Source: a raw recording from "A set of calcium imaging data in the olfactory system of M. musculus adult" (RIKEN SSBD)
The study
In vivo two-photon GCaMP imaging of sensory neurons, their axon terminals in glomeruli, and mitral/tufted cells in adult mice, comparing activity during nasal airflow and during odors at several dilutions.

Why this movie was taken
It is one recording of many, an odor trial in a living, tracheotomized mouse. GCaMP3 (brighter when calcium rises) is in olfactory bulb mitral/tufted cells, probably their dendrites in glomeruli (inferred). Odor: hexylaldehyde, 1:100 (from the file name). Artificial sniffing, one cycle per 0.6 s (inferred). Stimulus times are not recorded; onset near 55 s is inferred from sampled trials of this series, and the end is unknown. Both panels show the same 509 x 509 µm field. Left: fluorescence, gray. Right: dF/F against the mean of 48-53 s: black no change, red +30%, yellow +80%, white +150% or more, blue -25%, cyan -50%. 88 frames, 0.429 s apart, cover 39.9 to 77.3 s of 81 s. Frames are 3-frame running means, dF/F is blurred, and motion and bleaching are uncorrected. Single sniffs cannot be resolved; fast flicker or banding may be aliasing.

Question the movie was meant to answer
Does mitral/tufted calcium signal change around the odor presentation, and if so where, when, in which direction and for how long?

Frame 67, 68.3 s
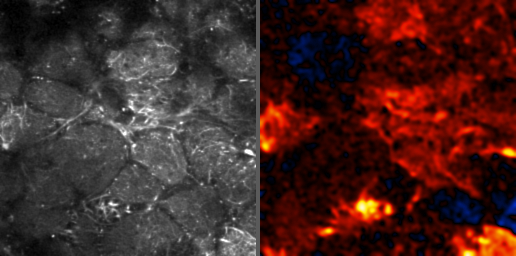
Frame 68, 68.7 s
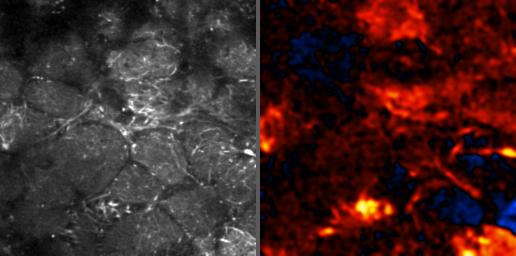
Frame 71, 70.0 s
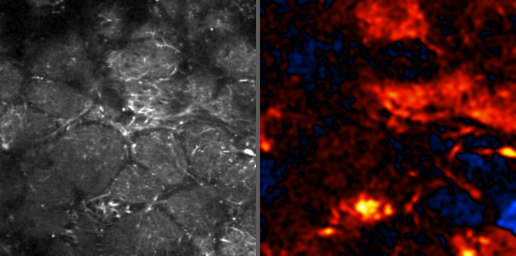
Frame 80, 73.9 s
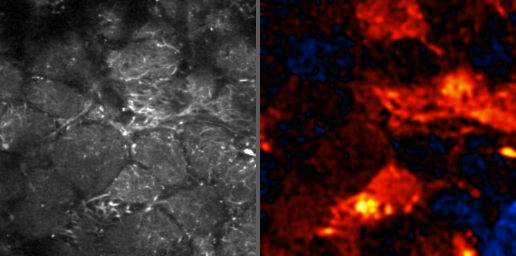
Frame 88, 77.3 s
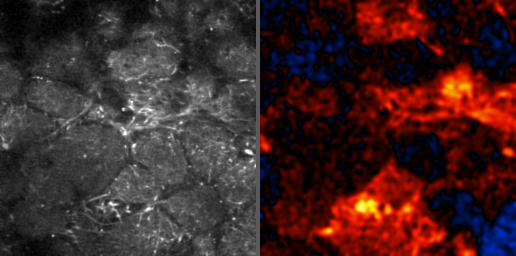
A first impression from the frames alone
Late excitation recruits neighbours around a cluster that never switched off. Seen: the small glomerulus, near baseline at 68.3 s, ramps from about 70 s to about +25% at 73.9 s. The large glomerulus then lifts from 75.2 s to about +20-25% by 76.9 s. Both border the puncta cluster, which stays bright throughout, while the leading glomerulus stays slightly low. Notes record the late rises in two repeats. Inference: the persistent cells could seed recruitment of their neighbours, for example through external tufted or short-axon circuits. Separate odor-off responses or recovery of receptors to a remaining trace would look similar, and adjacency does not prove spread.

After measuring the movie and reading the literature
Some glomeruli light up again after odor ends
In one patch of a mouse's olfactory bulb, the same few smell-processing units became active again seconds after the odor apparently stopped in all three recordings, without a consistent sign that the activity spread from the cells that had stayed bright.

First, what could not be tested: no stimulus record, sensory-axon movie, blank, dose series or silencing is available, so the cause is open.

What is seen is solid. Both glomeruli named by the first reader rise late in 3 of 3 trials. The small one falls from about +46% to near baseline at 68.7 s and recovers to about +30% by 74 s. The large one sits near baseline until about 74 s, then reaches about +33% (+50-60% in the repeats). Of 16 regions measured, four rise in every trial and ten in none, so this is not a global change. Drift explains at most 1.6%; slight softening of focus late in the movie did not move the means of quiet glomeruli appreciably. The running mean blurs timing by about a second but cannot create rises lasting several seconds.

The history of these glomeruli changes the meaning. The small one was active throughout the odor. The large one had responded to odor onset with about +200% and then collapsed. Both are re-activations and not fresh recruitment.

Spread from the puncta is not supported. Two regions more than 250 um away also rise in 3 of 3 trials, one before the large glomerulus and one 1-2 s after it. Latency does not increase with distance, and the puncta fade without any preceding rise. Evidence the other way: rising tissue is densest near the puncta, and in the main trial the far part of the large glomerulus lags the near part by 0.86 s, although this reverses in both repeats. Fast spread or a permissive role remains possible.

Late rise goes better with a transient odor response (rho 0.53-0.64 over 16 regions) than with distance (-0.04 to -0.14). This is post hoc, in one field, and has clear exceptions: the most transient, leading glomerulus never rises before the movie ends, and the small glomerulus rises despite a sustained response. The tile version depends largely on the large and right-edge glomeruli. Timing of recovery is not significantly related to transience.

My best guess (about 45%, inferred) is recovery from adaptation, saturation or block as residual odor clears. A circuit OFF response or release from inhibition (about 35%) is nearly as good; seeding by the puncta is about 10%.

The nearest paper opened, PMC13066794, already reports long, glomerulus-specific post-odor activity in mouse mitral/tufted dendrites. What may be left is a delayed second activation of glomeruli that were strongly but briefly excited. The source paper could not be read. A repeatable, modest variation on a known kind.

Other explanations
1) Circuit OFF response or release from post-odor inhibition, about 35%. FOR: dip then rise in small and upper-right; published mitral/tufted OFF responses. AGAINST: 5-6 s delay in large and right-edge. Not separable here.
2) Puncta seed their neighbors (first reader), about 10%. FOR: small and large touch the cluster; among 8-px tiles rising is commonest within 100 um and rise falls with distance (rho -0.40, -0.35, -0.39), though this comes from a few glomeruli; in the main trial the far part of the large glomerulus lags the near part by 0.86 s in cross-correlation. AGAINST: that lag reverses in the repeats (-0.21 and -0.54 s), and half-rise times agree within about one frame; latency does not increase with distance (tile rho -0.45, 0.04, 0.09); two regions over 250 um away rise in 3 of 3 trials; the puncta do not rise first. Spread faster than roughly 100 um/s would not be resolved, and a permissive role is untested.
3) Valve, airflow or second odor exposure, about 7%: staggered onsets argue against a sharp second pulse; no valve trace.
4) Focus, motion, bleaching or display, about 3%: see observation details.

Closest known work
PMC13066794 (passages opened), the nearest: two-photon mitral/tufted glomerular calcium in mice, with OFF ensembles mostly distinct from ON, rebound excitation, and post-odor information lasting many seconds. Same: glomerulus-specific post-odor activity. Left as possibly new: glomeruli that were strongly but transiently ON re-activate after about 5-6 s (large and right-edge here). Its figures were not seen and may include such traces.
PMC3578271 (passages opened): OFF responses in juxtaglomerular neurons, tied to offset by varying duration; different cells.
PMC4219419 (passage opened): occasional mitral-cell off-responses, diverse time courses.
PMC8059884 (passages opened): adapting and slow glutamate input to mitral/tufted cells that matches their calcium; supports an input-driven account, no delayed second response in passages read.
PMC4585128 (passages opened): prolonged odor reduces responses through peripheral adaptation; no late rebound in passages read.
PMC11908152 (passages opened): nothing on offset returned.

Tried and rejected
Spread from the puncta: not supported, with the exceptions listed under rivals. Distance to any persistently bright structure: rank-regression weights -0.07, 0.02, -0.02 beside transience 0.34, 0.41, 0.43. Recovery order set by transience: direction consistent, not significant; withdrawn as a claim. 'Weaker puncta, larger rebound' across trials: withdrawn, since late puncta are about +111, +112, +96% and the small glomerulus's rise shrinks (+22, +20, +15%) while the large one's grows. Peak size as predictor: no (rho 0.17, 0.09, 0.32). Drift, duplicates, saturation: too small.

